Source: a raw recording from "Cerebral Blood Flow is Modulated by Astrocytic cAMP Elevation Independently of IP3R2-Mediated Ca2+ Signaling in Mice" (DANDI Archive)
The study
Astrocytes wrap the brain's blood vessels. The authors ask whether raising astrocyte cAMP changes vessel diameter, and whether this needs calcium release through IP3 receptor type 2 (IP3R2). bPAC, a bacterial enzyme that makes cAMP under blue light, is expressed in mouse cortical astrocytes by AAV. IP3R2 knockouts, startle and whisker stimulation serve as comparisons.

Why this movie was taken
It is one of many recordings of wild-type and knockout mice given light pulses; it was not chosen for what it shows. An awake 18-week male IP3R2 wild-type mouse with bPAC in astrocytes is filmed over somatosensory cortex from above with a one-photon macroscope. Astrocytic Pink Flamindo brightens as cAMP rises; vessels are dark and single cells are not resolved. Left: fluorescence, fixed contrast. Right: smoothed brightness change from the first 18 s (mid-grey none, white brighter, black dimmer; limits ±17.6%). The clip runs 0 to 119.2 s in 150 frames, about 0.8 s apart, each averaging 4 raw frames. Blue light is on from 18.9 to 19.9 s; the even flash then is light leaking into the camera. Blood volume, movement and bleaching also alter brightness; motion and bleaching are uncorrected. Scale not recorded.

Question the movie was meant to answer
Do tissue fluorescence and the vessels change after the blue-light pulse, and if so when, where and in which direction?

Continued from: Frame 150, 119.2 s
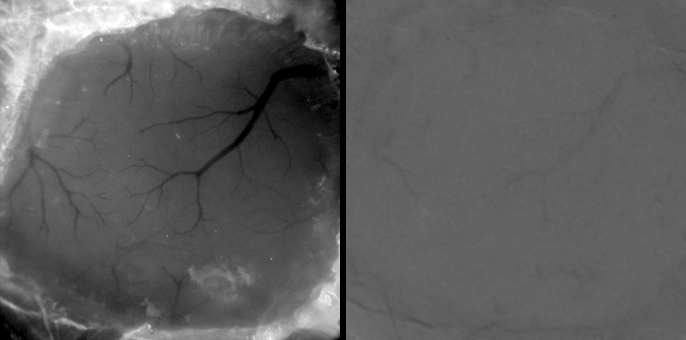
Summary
Astrocytes tile the cortex and wrap its vessels with endfeet. In this mouse, blue light drives bPAC to make cAMP in them, Pink Flamindo reports it, and phosphodiesterases break it down. Before the light, the sensor was nearly flat while vessels swung by about 2% between pale and dark (0.0 to 18.4 s). The flash at 19.2 s was mostly leak. By 20.8 s most of the tissue rise was already present; it grew a little to 24.8 s, strongest between the trunk's fork and the neighbouring tree, stayed near its peak until about 32 s, and fell to half by about 54 s. Mottled patches remained at 76.0 s and traces until about 95 s. By 119.2 s the cortex was evenly about 4% below its starting level. The rim dims too, and the drift before the light predicts about this much, so bleaching or lamp drift explains it better than cAMP below rest. The vessels paled slightly after the light, then darkened strongly from 25.6 to 28.8 s. Afterwards they kept swinging, often paling just after the mouse moved (47.2, 66.4, 88.0, 98.4 and 111.2 s).

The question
The movie answers partly. Tissue fluorescence clearly rises after the light across the window, peaks between 24.8 and 32 s at about 13% on average, then falls over about a minute. Astrocytic cAMP is the likeliest cause. A startling air puff raised no detectable astrocytic cAMP in other work (PMC6981284), but without a bPAC-free control, arousal and blood volume remain contributors.

The vessels darken together at 25.6 to 28.8 s, about twice as deeply as any swing before the light, and the lower trunk is 3 to 4% wider from 24.8 to 28.0 s. This suggests a brief gain in blood with slight dilation. It is not clearly due to bPAC: the mouse moved between 19 and 24 s, a similar pale-then-dark sequence follows movement at 88 to 94 s without light, and a second recording of this mouse shows no comparable darkening or lower-trunk widening at that delay. The longer moderate darkness, to about 60 s, tracks the tissue signal and is probably masking by blood. Wild-type and knockout recordings share that masking. No sustained dilation or constriction is visible, and one wild-type recording cannot test IP3R2 dependence.

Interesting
1. The cAMP signal outlasts one second of light by about a minute, with a plateau of several seconds. In neurons a bPAC-driven cAMP current halved in about 10 s (PMC8522238). Limited phosphodiesterase activity, high cAMP output or sensor saturation could prolong it here. I am sure of the persistence, which other recordings repeat, but bleaching makes the rate uncertain. Weaker pulses, phosphodiesterase inhibitors, a bPAC-free control and bleaching correction would test it.

2. The last signal is mottled, between the fork and the neighbouring tree and equally beyond the fork (76.0 to 91.2 s). Astrocyte groups may differ in cAMP production or clearance; uneven expression or light is equally plausible. I am fairly sure the patches are real. Repeated pulses, expression maps and two-photon imaging would separate these.

3. Small shifts of the whole window come just before or with vessel paling (13.6, 45.6, 64.8, 96.8 and 110.4 s), often with darkening a few seconds later. In other work, running quickly lowers the haemoglobin content of large draining veins before cortical blood volume rises (PMC11931294), so the trunk may be a vein emptying and refilling. I am fairly sure of the link with movement, but not whether the light startled the mouse into moving at 19 to 24 s. Body and pupil video, sham light and bPAC-free mice would test it.

